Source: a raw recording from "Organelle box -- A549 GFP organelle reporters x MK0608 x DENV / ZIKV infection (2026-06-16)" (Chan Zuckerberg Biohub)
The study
Live A549 human lung adenocarcinoma cells, each well with one GFP organelle marker and one mCherry virus reporter, are filmed with or without dengue or Zika virus, and with MK-0608 (an inhibitor of viral genome replication) or its solvent DMSO.

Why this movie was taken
It is one of 16 fields of the Zika plus MK-0608 (30 µM) well; uninfected and DMSO wells are for comparison. Fields of a well may overlap and are not independent replicates. Top left: GFP-TOMM20 (mitochondrial outer membrane), maximum projection that may miss part of the cell depth. Top right: label-free phase, one plane. Bottom left: mCherry pAL17, a ZIKV translocation sensor; from general knowledge, such sensors sit at the endoplasmic reticulum and enter the nucleus once cut by viral protease. Bottom right: merge, GFP green, mCherry magenta. Spinning-disk confocal, 0.353 µm per pixel, gamma 0.7; the brightest parts can saturate. Four frames, 6 h apart; filming began a few hours after virus addition, dose not given. Cells may move, divide or detach unseen between frames. No bleaching, drift or focus correction.

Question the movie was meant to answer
In Zika-exposed cells given MK-0608, where is the sensor, and what do mitochondria and cells look like, over 18 h?

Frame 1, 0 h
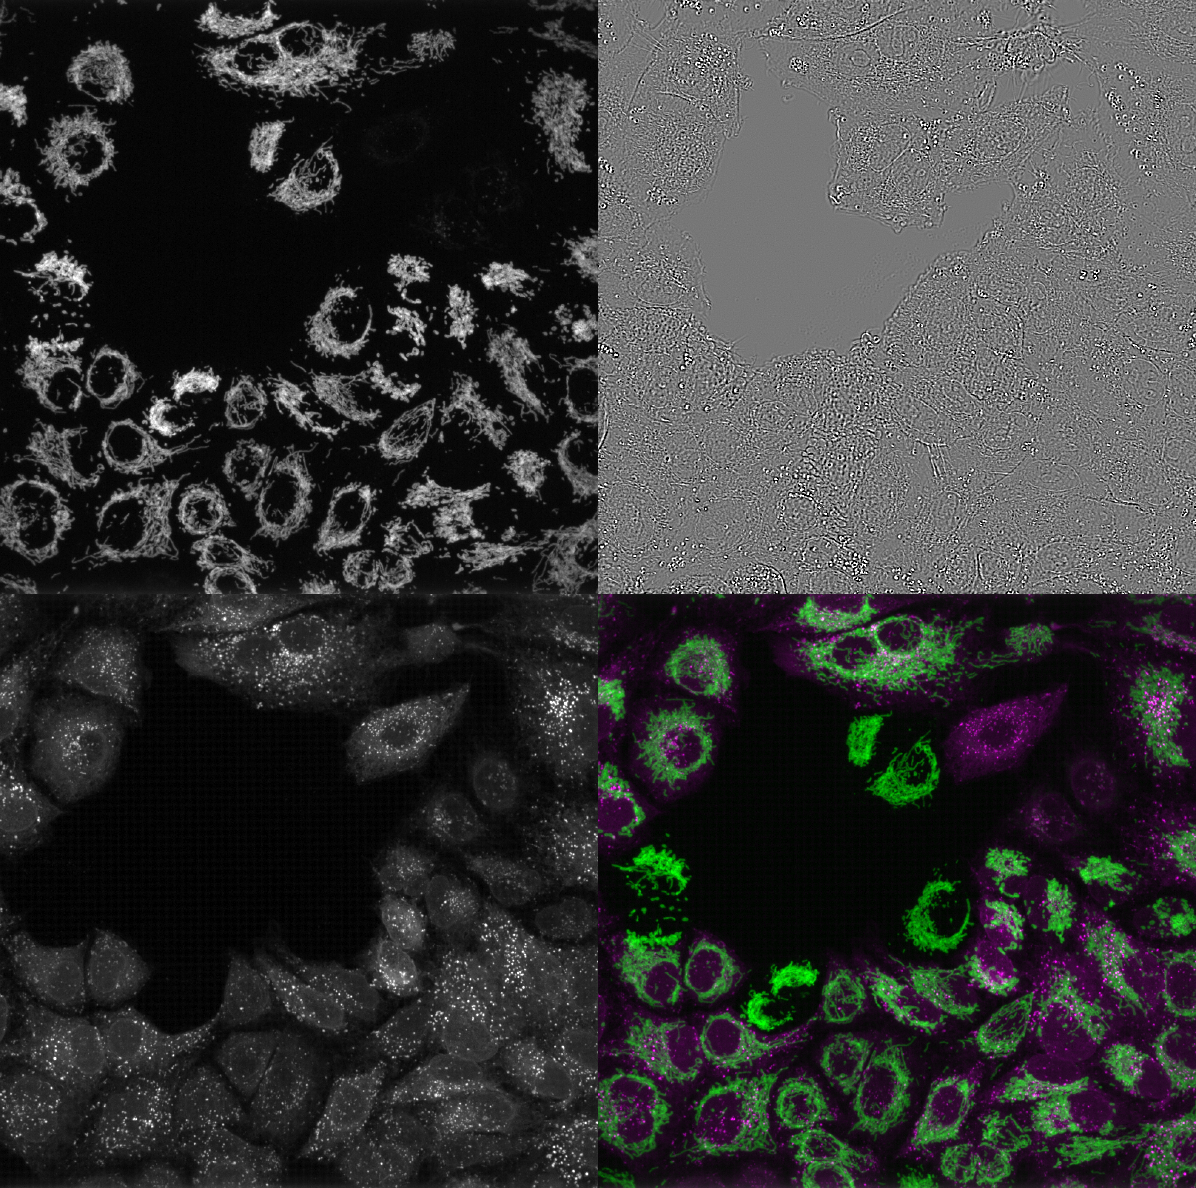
These A549 lung epithelial cells carry two reporters of a possible Zika infection. Zika RNA is translated at the endoplasmic reticulum into a polyprotein that the viral NS2B-NS3 protease helps cut, and the viral polymerase then copies the genome, multiplying the template for more protease. MK-0608, a nucleoside analogue, should block that copying. The pAL17 sensor should therefore stay outside the nucleus if the drug holds, and accumulate there if protease builds up. GFP-TOMM20 reports mitochondrial shape, which infection or drug stress could alter.

At this early point the culture looks largely healthy. The cells form a spread sheet around a cell-free gap, without widespread rounding. Most mitochondria are threadlike networks wrapped around the nuclei, though a few cells hold shorter pieces or compact clumps. The sensor is diffuse with many cytoplasmic puncta, and no nucleus clearly stands out above its cytoplasm. The puncta are possibly lysosomes, since mCherry survives acid, or sensor aggregates.

Expression is uneven: several cells at the gap have TOMM20 but almost no sensor, so they cannot report protease, while a spindle-shaped neighbour shows the reverse. A non-nuclear sensor this early cannot separate drug block from uninfected cells or infection too young to detect.

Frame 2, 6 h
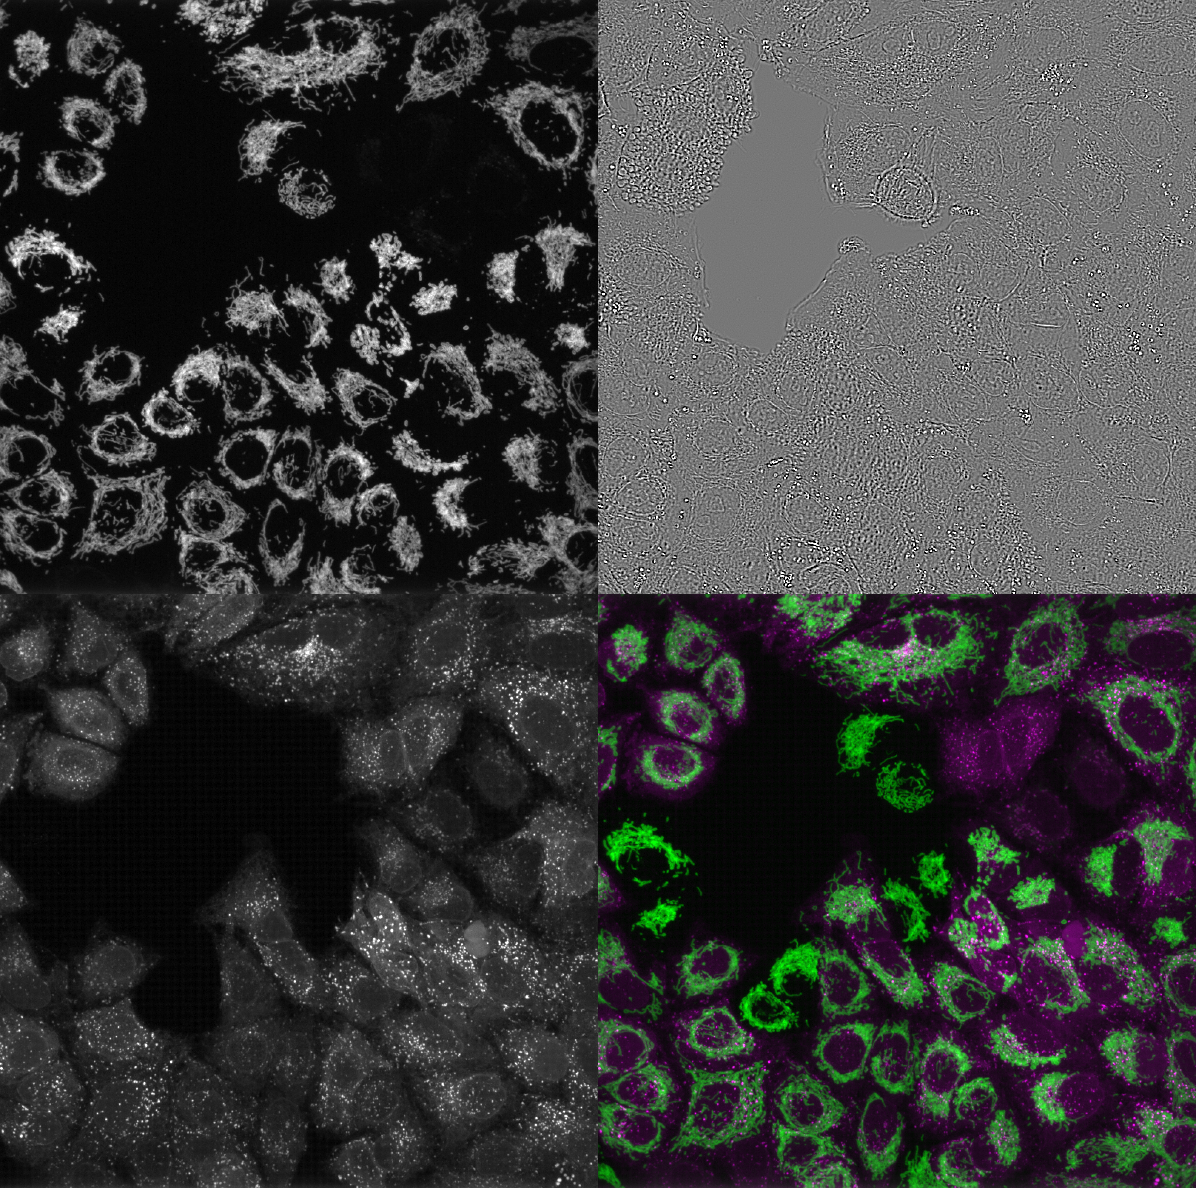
The A549 cells are still migrating and probably dividing, and there is no field-wide sign of protease activity. Edge cells have spread into the gap, narrowing it. The spindle-shaped sensor-only cell has apparently been replaced by two cells side by side, most simply its daughters. One TOMM20-only cell at the gap has rounded up with filaments scattered across its body, which fits mitosis better than death, though one frame cannot settle it.

In nearly all cells the sensor remains diffuse and punctate, without nuclear accumulation. One small, smooth, sensor-bright body among the punctate cells could be a nucleus or a rounded cell fragment. In the large cell above the gap, puncta have gathered beside the nucleus, as lysosomes carried inward along microtubules would, though aggregates can do the same.

Most mitochondria stay threadlike; short, thick pieces persist in a minority. That fits drug block without widespread toxicity, but uninfected cells would look alike.

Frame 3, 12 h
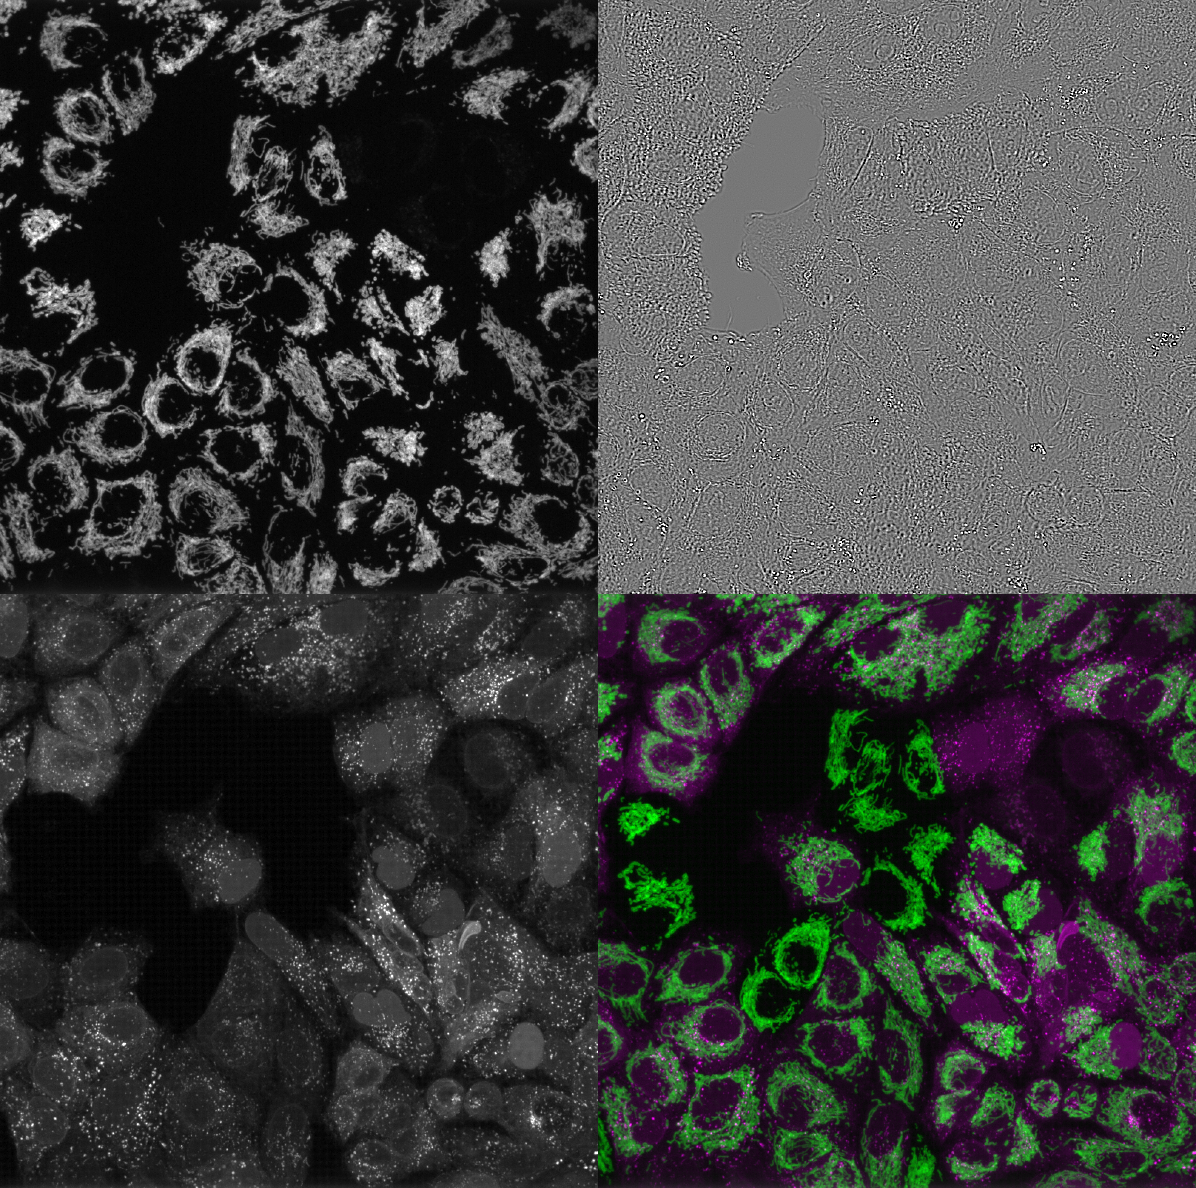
The sensor has now moved into the nuclei of roughly ten A549 cells, the first clear sign in this field that viral protease is probably cutting it. In the punctate gap-edge cell the nucleus, about level with its cytoplasm at 6 h, is now nearly twice as bright; one of the two sensor-only cells and several cells deeper in the sheet agree, while most cells lack this contrast. Uninfected fields stay almost free of such nuclei and a vehicle-treated Zika field has far more by now, so the signal is probably viral and the drug probably delays it. Replication may be partly escaping MK-0608, or incoming genomes, translated without being copied, may supply enough protease. The smooth body seen at 6 h stays unexplained: a streaked bright crescent, unlike a nucleus, now lies there, so a fragment remains possible.

The large cell with two nuclei above the gap has exchanged long mitochondrial threads for shorter, packed pieces before either nucleus outshines its cytoplasm. Clumps beside several positive nuclei also occur without the signal, and the gap-edge cell keeps threads, so the cause is open. The rounded TOMM20-only cell is gone and more spread cells occupy its place, supporting mitosis. The gap has shrunk to about a third of its starting area, so positive cells still belong to a living sheet.

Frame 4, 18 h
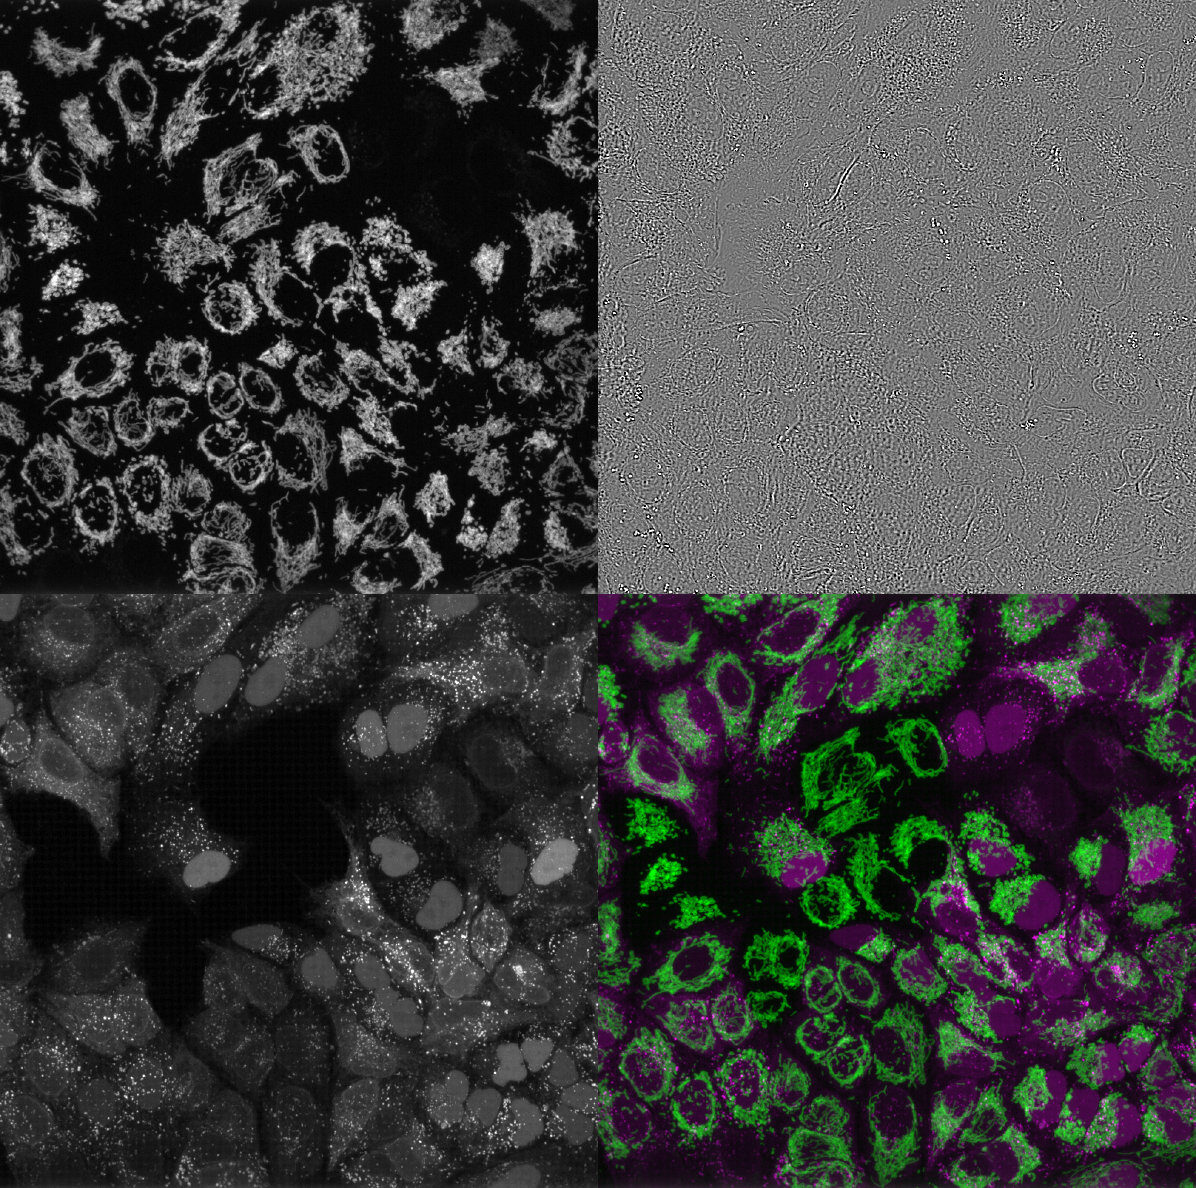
More A549 cells now hold the sensor in their nuclei, roughly two dozen, so cleavage has continued despite MK-0608. In the gap-edge cell the nucleus is about six times as bright as the cytoplasm, whose diffuse signal has fallen, as expected if cut sensor leaves the endoplasmic reticulum for the nucleus. Both nuclei of the large cell above the gap are now positive, as are those of many crowded cells deeper in the sheet. The second sensor-only cell, already beside its partner at 6 h, has turned positive too, so those two cells crossed at different times. Many punctate cells still lack bright nuclei. If the cleaved reporter is stable, steady low protease could produce this rise without growing replication.

The large cell's mitochondria remain short, packed pieces, whereas the gap-edge cell, strongly positive, keeps a tangled network beside its nucleus. Sensor cleavage and mitochondrial shortening therefore do not go together in every cell, and infection, drug and crowding all remain possible causes.

Small paired cells with filamentous mitochondria suggest recent divisions, and phase now shows the gap closed by thin spread margins, without widespread rounding. A vehicle-treated Zika field has about three times as many clearly bright nuclei, while uninfected fields have almost none. That favours partial or delayed inhibition over complete block, though single fields cannot size the effect.

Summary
These A549 cells report Zika protease activity through pAL17, which should enter the nucleus when cut; MK-0608 should limit protease by blocking genome copying. At 0 h the cells formed a living sheet around a gap of about 3,900 µm², with mostly threadlike mitochondria and a diffuse, punctate sensor. At 6 h edge cells had advanced, a sensor-only cell had apparently divided and one TOMM20-only cell had rounded up, probably for mitosis. The sensor stayed mostly outside nuclei; one smooth bright body was never identified. By 12 h roughly ten cells had sensor-bright nuclei, and the rounded cell's place held several spread cells. By 18 h roughly two dozen nuclei were positive, and the gap-edge cell's nucleus had gone from level with its cytoplasm at 6 h to about six times as bright. The gap closed without widespread rounding. Sensor cleavage thus probably rose while the cells kept migrating and apparently dividing.

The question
The movie answers the descriptive question largely, but drug efficacy only partly. The sensor is mainly cytoplasmic at 0 and 6 h, nuclear in a minority at 12 h and in more cells at 18 h, though many cells still lack nuclear accumulation. Mitochondria range from threads to short clumps throughout, as in uninfected fields, with no field-wide shift in branch length. One large cell with two nuclei shortened its mitochondria by 12 h, before its nuclei became positive; the strongly positive gap-edge cell kept a network. Cells remain spread. Three uninfected fields show almost no bright nuclei, another drug-treated Zika field shows the same late rise, and a vehicle-treated Zika field has many more positive nuclei from 12 h. The signal is therefore probably viral and the drug probably delays or reduces it without abolishing it. In other work the same nucleoside halved Zika replication or its effects in cultured cells at about 1 to 20 µM, depending on assay, and lost potency gradually when added after about 10 h (PMC4862633), so incomplete block at 30 µM is plausible. This movie cannot distinguish escape from drug block, translation of incoming genomes and accumulation of stable cleaved reporter. More fields per well and viral RNA measurements are needed.

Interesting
1. Some positive nuclei at 12 and 18 h are notched or kidney-shaped, and such nuclei are common in the vehicle-treated Zika field, whereas nuclei in an uninfected field look mostly oval. In other work Zika replication sites gather on one side of the nucleus in A549 cells (PMC13288479), so they might indent it; that step is a guess, and dim uninfected outlines are harder to judge. Staining double-stranded RNA, NS3 and lamin would test this.

2. Positive nuclei cluster deeper in the sheet at 18 h. Inheritance through division, local viral spread or uneven sensor expression could explain this. The two sensor-only cells, side by side since 6 h, turned positive one after the other, so even probable sisters differ in timing. The clustering is fairly clear, its cause is not. Faster imaging with lineage tracking, and antibody that neutralizes released virus, would separate these.

3. Cytoplasmic puncta persist in positive cells, including the gap-edge cell, while the diffuse cytoplasmic signal falls. Puncta are equally present in uninfected cells, so they are not a sign of infection; part of the mCherry may sit in lysosomes or aggregates and never reach the nucleus. The persistence is clear, the identity a guess. A lysosomal dye and a protease-resistant sensor would test it.

